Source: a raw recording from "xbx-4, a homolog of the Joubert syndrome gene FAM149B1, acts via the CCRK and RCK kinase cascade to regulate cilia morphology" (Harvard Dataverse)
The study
Xbx-4 is the worm homolog of the Joubert syndrome gene FAM149B1. The authors filmed GFP-tagged XBX-4 in sensory cilia of live worms, wild type or mutant for dyf-18 (the worm CCRK kinase), in amphid, phasmid and AWA cilia.

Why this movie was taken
It is one of several wild-type AWA recordings, collected with dyf-18 recordings to examine reporter behaviour in cilia by kymograph. All deposited recordings are included, also those the authors filed as not moving or discarded; which group this one belongs to is not stated. It shows a live head at the cilia of the AWA olfactory neuron. Grey is XBX-4::GFP from a gpa-4-derived AWA promoter (promoter and tag order inferred from the file name); dendrites and autofluorescence may also appear. Single plane, one channel (488 nm), 512 x 512 px, 0.133 µm per pixel; 211 frames, 0.301 s apart, 0 to 63.2 s. No stimulus is recorded; age, immobilisation and orientation are unknown. Lightly smoothed, fixed contrast (gamma 0.73; brightest spots may clip), no bleach correction. Probably motion-aligned before deposit, so shifting black edges and whole-image jumps or rotations may be artefacts.

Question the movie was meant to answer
Where is XBX-4::GFP in wild-type AWA cilia, and does its distribution change over about a minute?

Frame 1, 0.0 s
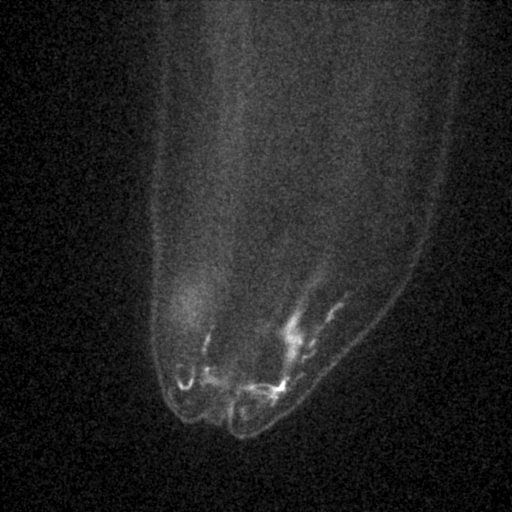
The paired AWA olfactory neurons each send a dendrite to the nose, ending in a cilium that splits into many fine branches held within the amphid sheath glia. This large membrane area carries odorant receptors, such as ODR-10 for diacetyl. In C. elegans cilia generally, kinesin-driven intraflagellar transport carries cargo outward and dynein returns it, while kinases such as DYF-18/CCRK tune cilium length and transport. XBX-4 is the homolog of a Joubert syndrome protein; this recording asks whether, in wild type, it is held in place, diffuses or travels.

At the start, XBX-4::GFP already occupies an elaborate ciliary arbor. On the better-focused side, a dendrite widens into a bright swelling, probably the distal dendrite and cilium base, and continues as a stalk to an intense node near the nose tip. Thin processes loop from the node toward the mouth, and broken, beaded segments run back alongside the stalk, probably branches weaving through a single focal plane. The opposite side shows only short pieces and a U-shaped filament, probably the partner cilium caught obliquely. The node may reflect enriched XBX-4 or simply converging branches. The faint body outline is probably cuticle autofluorescence. Movement cannot be judged yet.

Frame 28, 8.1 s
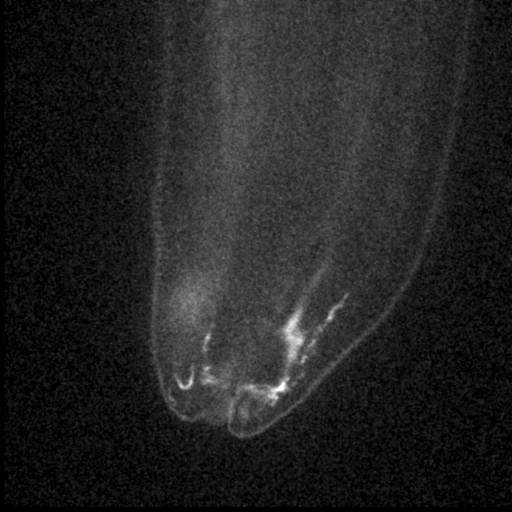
The AWA cilia keep XBX-4 in nearly the same distribution over these eight seconds. The swelling at the presumed cilium base brightens by about an eighth, peaks near 7 s and starts to fall back. The stalk, node and recurrent branch rise slightly with it, and no wave of signal leaves the base or builds up in the branches. A small focus improvement explains a shared rise better than delivery from the dendrite, which barely brightens. The pool is therefore either retained or in balanced exchange. This does not exclude transport: intraflagellar transport in other C. elegans cilia runs at roughly 0.5 to 1.3 µm/s, so individual particles could cover the 7 µm or so from swelling to node without altering the average pattern.

The branch running back beside the stalk now looks more continuous, while the dendrite behind the swelling is sharper and the outer arm of the partner cilium's U is more complete. Because these changes affect both sides together, they probably reflect a slight tilt or focus shift of the head rather than branch growth or XBX-4 redistribution. The filled gaps support the earlier reading that the beading partly comes from branches weaving through the focal plane.

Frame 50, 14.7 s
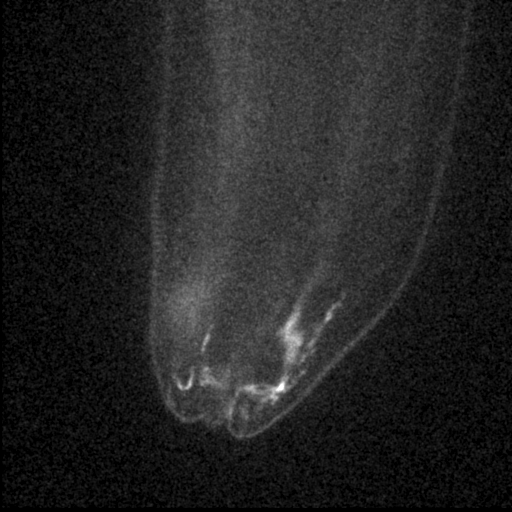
The AWA cilia hold XBX-4 in the same arrangement for another 6.6 s, but the whole arbor dims together. The swelling loses nearly a fifth of its signal, and the stalk, node, recurrent branch and partner U each lose about a tenth or somewhat more. The order of brightness is unchanged and the U persists, so neither cilium visibly extends or retracts branches. Material leaving the base should brighten the stalk or branches, and neither does so. A focus change explains a loss shared by both cilia; bleaching can account for only a small part, because the head's overall glow falls by just a few percent.

A soft glow on the partner side lies at about the same depth behind the nose as the focused swelling, so it is probably the partner's cilium base and distal dendrite lying out of focus.

Small beads in the recurrent branch flicker without a clear run toward base or tip. Particles at typical intraflagellar transport speeds would be hard to follow between these roughly one-second views, so a stable bulk pool is supported, but immobility of individual XBX-4 molecules is not.

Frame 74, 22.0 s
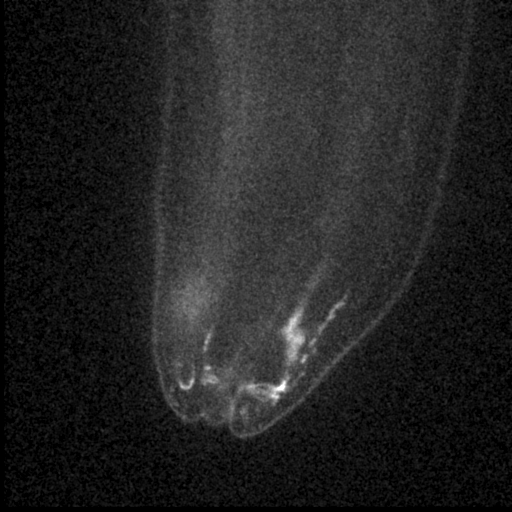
The AWA cilia keep XBX-4 in the same places. The swelling at the presumed cilium base dims a little further until about 17 s, then regains part of its brightness by 22 s, and the stalk, node and recurrent branch recover with it. This shared reversal favours a focus change over loss of protein, and makes bleaching an unlikely main cause of the earlier dimming. Fresh delivery from the dendrite could also brighten the base, but no packet arrives along the dendrite, which stays as dim as before.

Beside the stalk, the recurrent branch resolves into more distinct beads. The clearest bead holds its position over the last two to three seconds, when a particle at typical intraflagellar transport speed would have moved at least a micrometre. These beads are therefore probably fixed: local XBX-4 accumulations, or stretches where a branch crosses the focal plane. In the partner's U, a spot at the outer end brightens while the inner arm fades slightly, which fits a slight head tilt better than growth. Dim moving particles remain possible.

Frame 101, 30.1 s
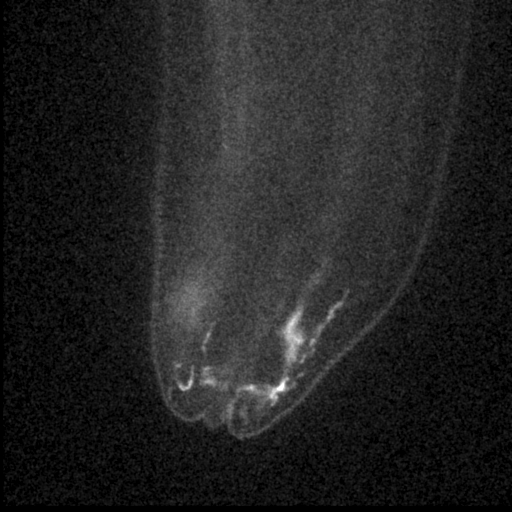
The AWA cilia keep XBX-4 in the same compartments, while a small change in focus or tilt reveals more of the fine branches. The beads linking the node to the recurrent branch roughly double in contrast by 30 s, the spot at the outer end of the partner's U brightens, and the partner's short strand becomes visible farther back. Changes in both cilia at once, with the node and the better-focused branches holding their places to within about a tenth of a micrometre, fit branches coming into the focal plane rather than remodelling or XBX-4 redistribution. The strands running from the node toward the mouth flicker between views but keep their narrow loop on average.

The linking beads form a line from the node to the recurrent branch, so that branch probably arises near the node and bends back toward the dendrite.

The swelling at the presumed cilium base stays bright, with no sustained spread into the stalk. The bead beside the stalk that was clearest at 22 s dims and brightens in nearly the same place, as expected for a fixed accumulation or a branch crossing the plane. No bead shows a consistent run, although exchange of XBX-4 is not excluded.

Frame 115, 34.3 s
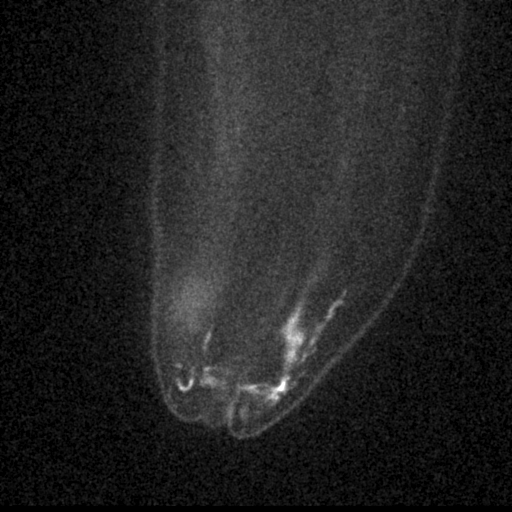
The head begins to turn around the AWA cilia, which keep XBX-4 in the same compartments. The body wall behind the nose drifts by about a micrometre and tilts by nearly two degrees, while the nose at first barely follows, so the head bends slightly. Head muscle activity could drive this, though no muscle is visible. Because the recording is aligned on the better-focused cilium, the motion appears in the tissue around it.

As this happens, the beads between the node and the recurrent branch fade, and the partner's short strand loses about a micrometre from its rear end. The branch's outer end remains visible throughout. Branches leaving the focal plane explain these joint changes better than XBX-4 movement.

The swelling at the presumed cilium base, the stalk and the node hold their order of brightness, with no packet leaving the base and no build-up in the branches. Retention or balanced exchange would both look like this. No bead makes a sustained run, but faint particles within the bright stalk could go undetected.

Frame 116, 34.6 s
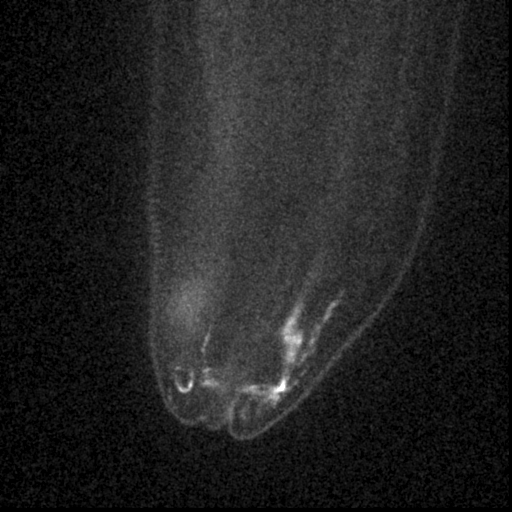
The nose now swings to follow the body wall, turning by about half a degree within this 0.3 s step and carrying the AWA branches through the focal plane. Relative to the better-focused cilium, the partner's U-shaped filament and the lip on that side move together toward the tip by about 0.2 µm, and the body wall behind the nose shifts by a further 0.3 µm or so. The cilium is therefore carried by the tissue around it.

The U shows both arms, the outer one joining the spot at its end. This arm was also visible at 33.7 and 34.0 s and was only fainter for one view at 34.3 s, so its return is not growth or transport; the two pieces are probably one continuous looped branch.

The swelling and recurrent branch begin to dim while the node does not. That could look like XBX-4 leaving the base, but no signal builds up elsewhere and the dimming starts with the swing, so a focus change is more likely. The presumed base, stalk and node keep their order of brightness.

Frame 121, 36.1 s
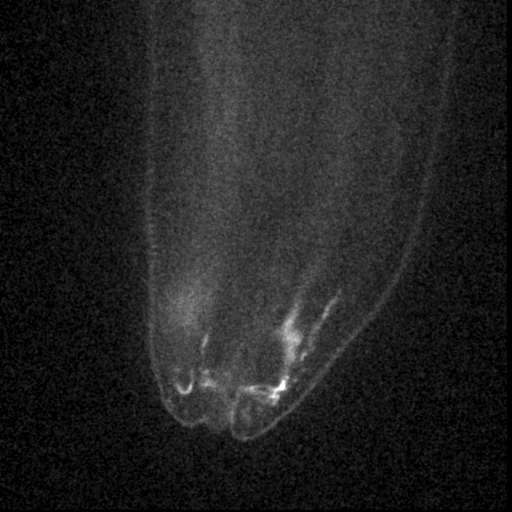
The nose keeps turning the same way, reaching about two and a half degrees from its starting orientation, so the AWA branches are sampled at a new tilt. The partner's U, patch and lip move a further 0.2–0.3 µm toward the tip together, and the body wall behind the nose shifts by another 0.6 µm or so. The nose and body wall have now turned by nearly the same angle, so the head is moving as one piece rather than bending.

Both arms of the U fade over about a second, leaving mainly its curved bottom. Real retraction should be far slower and need not affect both arms at once, so this fits a fixed loop tilting through the focal plane. The short strand nearer the midline sharpens into a rod that then holds its place for about a second. Intraflagellar transport at its usual speeds would have carried a particle 0.5 to 1 µm, so this is probably a branch segment in focus.

Since just before the swing, the swelling has lost more than a tenth of its signal, as has the recurrent branch, while the node is unchanged. No packet travels between them and nothing gains the lost signal, so defocus of the deeper structures remains likelier than export from the base.

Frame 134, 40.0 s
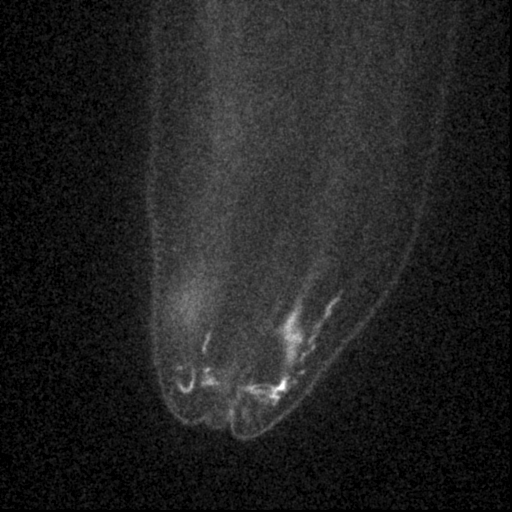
The head reaches its greatest turn at about 37.5 s and then begins to ease back, while the AWA cilia hold XBX-4 in the same compartments. The stalk dims by about 15 percent, the swelling stays at its lower level and the node falls slightly, so none gains what another loses and no packet passes between them. This fits tissue sitting a little off focus rather than XBX-4 redistribution.

The short rod on the partner side stays in place to within about 0.2 µm, varying only slightly in sharpness. At typical intraflagellar transport speeds, a particle would have covered about 2 to 5 µm, so this strengthens the reading of the rod as a stationary branch segment.

The faint beads between the node and the recurrent branch remain weak and vary from view to view without a sustained run. The partner's U-shaped filament regains a faint hook at its outer end as the turn eases, again fitting a fixed loop tilting through focus rather than regrowth. Bulk XBX-4 is stable, but exchange of individual molecules, or dim moving particles, would not show here.

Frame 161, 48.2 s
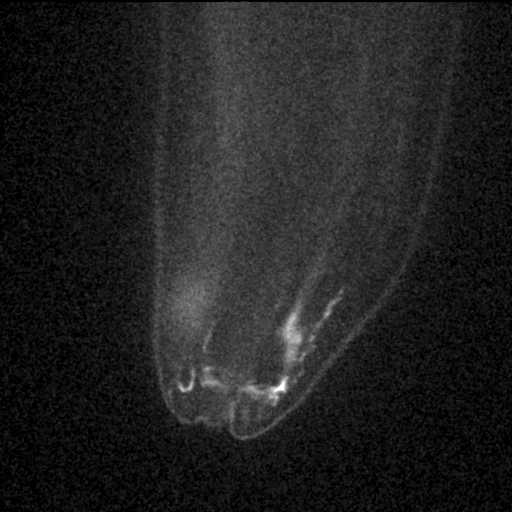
The head slowly turns back toward its starting orientation, and the AWA cilia keep their bulk XBX-4 pool in place. Well behind the nose, the body wall returns by about a micrometre on the partner side and half that on the other, with little movement near the tip. The nose lags behind it, so the head straightens gradually rather than in one piece.

On the partner side, the short rod becomes a thinner, dimmer strand with at most a faint extension at its rear, while its front end hardly moves. It is therefore not a particle travelling along the branch; a sloping process near the edge of focus is more likely, although dim XBX-4 spreading along it cannot be excluded. The patch nearer the midline is brightest near 44 s and then fades a little, and the U-shaped filament loses its outer hook. Different branches pass through best focus at different moments of the turn, which would explain why they do not change together.

On the better-focused side, the swelling and stalk remain dimmer relative to the node than before the turn, without any packet passing between them. The absence of recovery for over eight seconds means that slow loss cannot be dismissed from this interval alone, but the displaced head makes persistent defocus the simpler reading.

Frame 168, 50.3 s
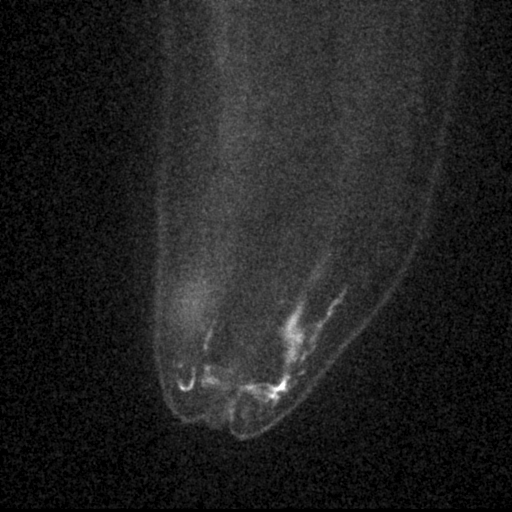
The AWA cilia keep XBX-4 in the same compartments for another two seconds, with no packet passing between the presumed base, stalk and node. The stalk regains nearly a tenth of its signal and the node brightens slightly as the head continues to straighten. A joint gain without loss from the swelling fits returning focus better than outward flow.

The partner cilium's thin strand keeps both ends roughly in place while beads along it brighten and dim without a consistent run. XBX-4 spreading along the strand should have extended it, so a fixed process in the focal plane is the likelier reading, although balanced exchange within it would look the same.

The partner's U-shaped filament intermittently regains a faint spot at its outer end, again without its curved bottom moving appreciably, as expected for a fixed loop near the edge of focus. The body wall well behind the nose shifts by about half a micrometre back toward its starting position while the tip barely moves. The recurrent branch also keeps its outer end and course, giving no sign of growth or retraction.

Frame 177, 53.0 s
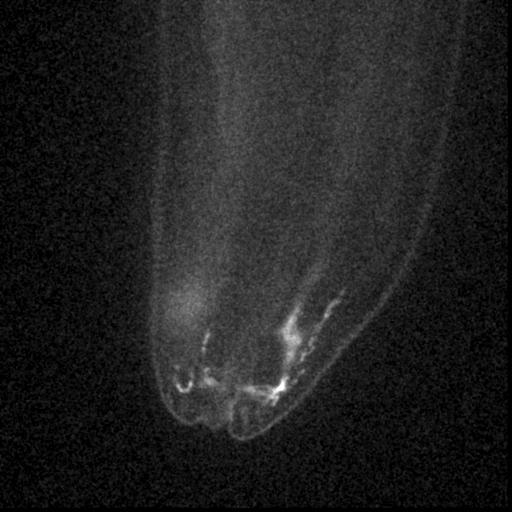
The AWA cilia still hold their bulk XBX-4 in the presumed base, stalk and node, with no packet passing between them, while the nose stops straightening at about 52 s and begins a second, smaller turn. 

The partner's thin strand reveals a faint rear extension of about 1.2 µm around 51.5–52.1 s, as the nose comes closest to its earlier orientation, and loses it within a second as the nose turns again. XBX-4 carried along the branch should have moved on or persisted. An extension that appears and disappears while the strand's front end stays put fits the rear of a sloping branch entering and leaving focus. The gap between the strand and the patch nearer the mouth stays weakly filled, so whether they are one process remains unproven.

By 53.0 s more of the U's outer arm appears, and the whole U has shifted about 0.15 µm toward the tip with the lip. Both moving together favours nose movement over growth or XBX-4 redistribution. Dim transport is not excluded.

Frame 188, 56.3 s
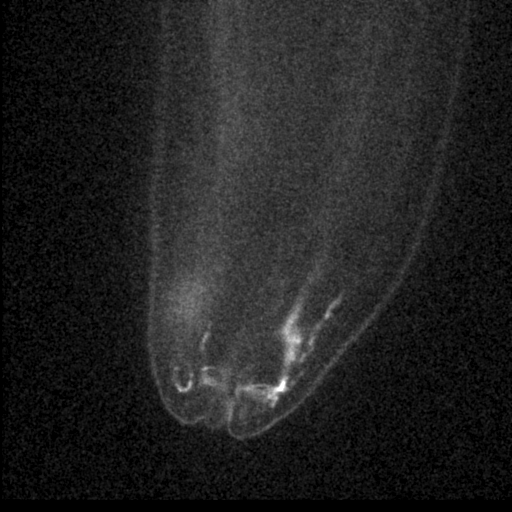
The AWA cilia keep their bulk XBX-4 in the presumed base, stalk and node, and the stalk recovers nearly a fifth of its brightness as the second nose turn peaks at about 54 s and eases. The node hardly changes and the swelling does not fall, so the stalk's gain need not be XBX-4 supplied by either. Together with its earlier loss during the first turn, the recovery favours defocus over lasting redistribution.

On the partner side, the outer arm of the U reaches its strongest so far, leaving it almost a closed oval by 56.3 s. This supports a single continuous loop tilting into focus. The patch beside it keeps its spot and bar, with a faint upper arm that flickers but shows no lasting change, while the bar loses about 15 percent. Opposite changes in neighbouring pieces of one cilium fit different depths passing through focus; exchange between them cannot be excluded, but no signal is seen travelling across.

The gap between the partner's thin strand and the patch remains weakly filled. The recurrent branch keeps its course and outer end, and no bead makes a sustained run.

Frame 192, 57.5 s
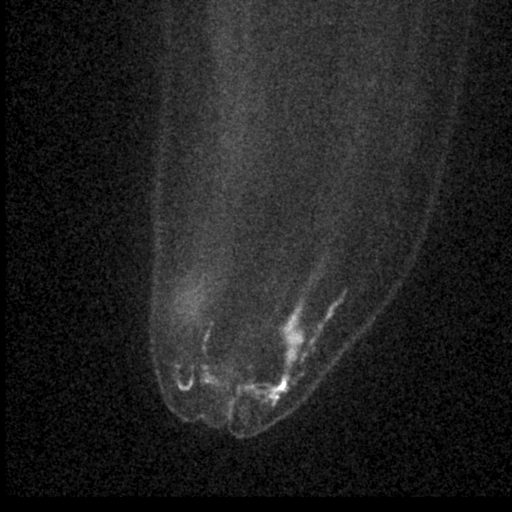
The nose eases back from its second turn, and the AWA cilia keep their bulk XBX-4 in the presumed base, stalk and node. On the better-focused side, the outer recurrent branch brightens by about 15 percent and becomes smoother and more continuous without extending appreciably. XBX-4 filling the gaps between beads could look similar, but no bead travels into them, and the swelling brightens slightly at the same time. Improved focus is therefore more likely.

The beads between the node and the recurrent branch also become clearer in roughly the same places, which supports the idea that they belong to one process leaving the node. At typical intraflagellar transport speeds a particle would cover only about 0.6–1.6 µm here, so dim transport is still not excluded.

The partner cilium does not clearly change. Its patch and the arms of the U flicker between single views, but both remain recognisable and the U's curved bottom stays in place, so nothing here indicates branch loss or retraction.

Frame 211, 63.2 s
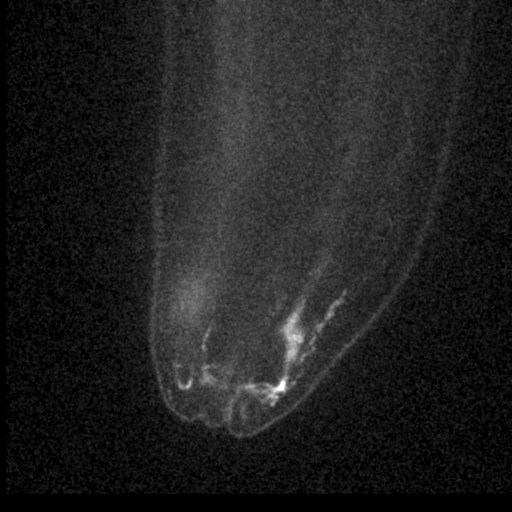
The AWA cilia end the minute with XBX-4 in the compartments where it began: the presumed base, stalk, node and fine branches, with no packet moving between them. The recurrent branch, smooth at 57.5 s, breaks into beads again while keeping its course and outer end. This reversal supports the focus explanation over XBX-4 filling the gaps. The head is also nearly back in its starting orientation, and the stalk is as bright as at the start.

The balance between structures is not identical. The node and stalk end at or slightly above their starting brightness, the swelling is a little dimmer, and the dendrite and the partner's fine branches are dimmer by some 15 to 25 percent. General bleaching should have dimmed the node too. A small remaining focus difference is the likeliest cause, with bleaching possibly hidden at the node by better focus; a modest shift of XBX-4 away from the partner's branches cannot be ruled out from one plane.

On the partner side, the patch remains recognisable, while the U keeps its curved bottom and an incomplete outer arm.

Over 63 s, the bulk XBX-4 distribution is broadly stable and neither cilium clearly remodels. Whether molecules are anchored, exchanging or carried dimly by intraflagellar transport remains open; photobleaching recovery, or kymographs of a branch staying in focus, would test this.

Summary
Each AWA olfactory neuron sends a dendrite to the nose, where its cilium branches to provide a large membrane area for odorant receptors. Motors and kinases such as DYF-18 help build and adjust cilia in C. elegans generally; neither is visible here. At 0.0 s, XBX-4::GFP already fills a swelling at the presumed cilium base, a stalk, a bright node and fine branches. One branch runs back beside the stalk, and the partner cilium shows a U-shaped loop and shorter pieces.

That arrangement persists to 63.2 s. No packet visibly travels from base to node, and neither cilium clearly grows or retracts. The main event is a head movement. The body wall starts to tilt after 30 s, the nose swings after it between 34.3 and 36.1 s to about 2.5 degrees, and both return slowly over the next 15 to 20 s, with a smaller nose turn near 54 s. The partner's loop and lip are carried together by about half a micrometre. During this movement the swelling, dendrite and recurrent branch lose 10 to 20 percent of their signal while the node does not. The stalk dims by 40.0 s and recovers by 56.3 s. The partner's strand gains and loses its rear end, and the outer arm of the U strengthens and fades. These changes probably reflect fixed branches moving through focus.

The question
Partly answered. XBX-4::GFP lies throughout the visible AWA cilium, brightest at the node and presumed base, with weaker signal in the dendrite and branches; 0.0, 30.1 and 63.2 s show this. The bulk arrangement does not clearly change in about a minute, although the swelling ends slightly dimmer and the dendrite and partner branches 15 to 25 percent dimmer, while the node does not. The head movement between 30.1 and 57.5 s shows why such changes cannot be read as redistribution.

No transport was detected. Along the swelling and stalk, tracks leaning toward the tip were no commoner than tracks leaning toward the base, whereas added test particles running at 0.8 µm/s every few seconds would have stood out at about 5 percent of the local signal. The same comparison in another wild-type AWA recording, AWA-wt_055, did show an excess of tipward tracks, so the absence here should not be taken as a rule for wild type. Rare or dimmer particles could still be missed. A stable pool also does not distinguish anchoring from exchange, and without a base or membrane marker, true enrichment is unproven.

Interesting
1. The recurrent branch extends several micrometres farther back than the presumed base. Electron microscopy shows AWA branches spreading within the sheath glia into neighbouring lips (PMC3965213), and wild-type AWA may also carry a few branches from the periciliary compartment (PMC11593760). The line of beads from the node favours a ciliary branch bending back, but the base may be misidentified, or the process may belong to another cell. The position is clear; its identity is uncertain. An AWA membrane marker with a transition-zone marker, imaged in three dimensions, would test this.

2. The swelling holds much more signal than the dendrite behind it throughout. XBX-4 could be retained near the ciliary entrance, where a regulator of cilium length might act, or the compartment may simply have more volume. Confidence in retention is low to moderate. Ratio imaging against soluble mCherry, then photobleaching the swelling, would separate these.

3. The partner's U keeps its curved bottom for 63 s and moves with the lip when the nose swings, suggesting a loop held mechanically by the surrounding tissue, perhaps the sheath glia. Confidence is moderate for stability over a minute, low for glial support. Imaging over hours with a labelled sheath, and after disrupting the glia, would test it.

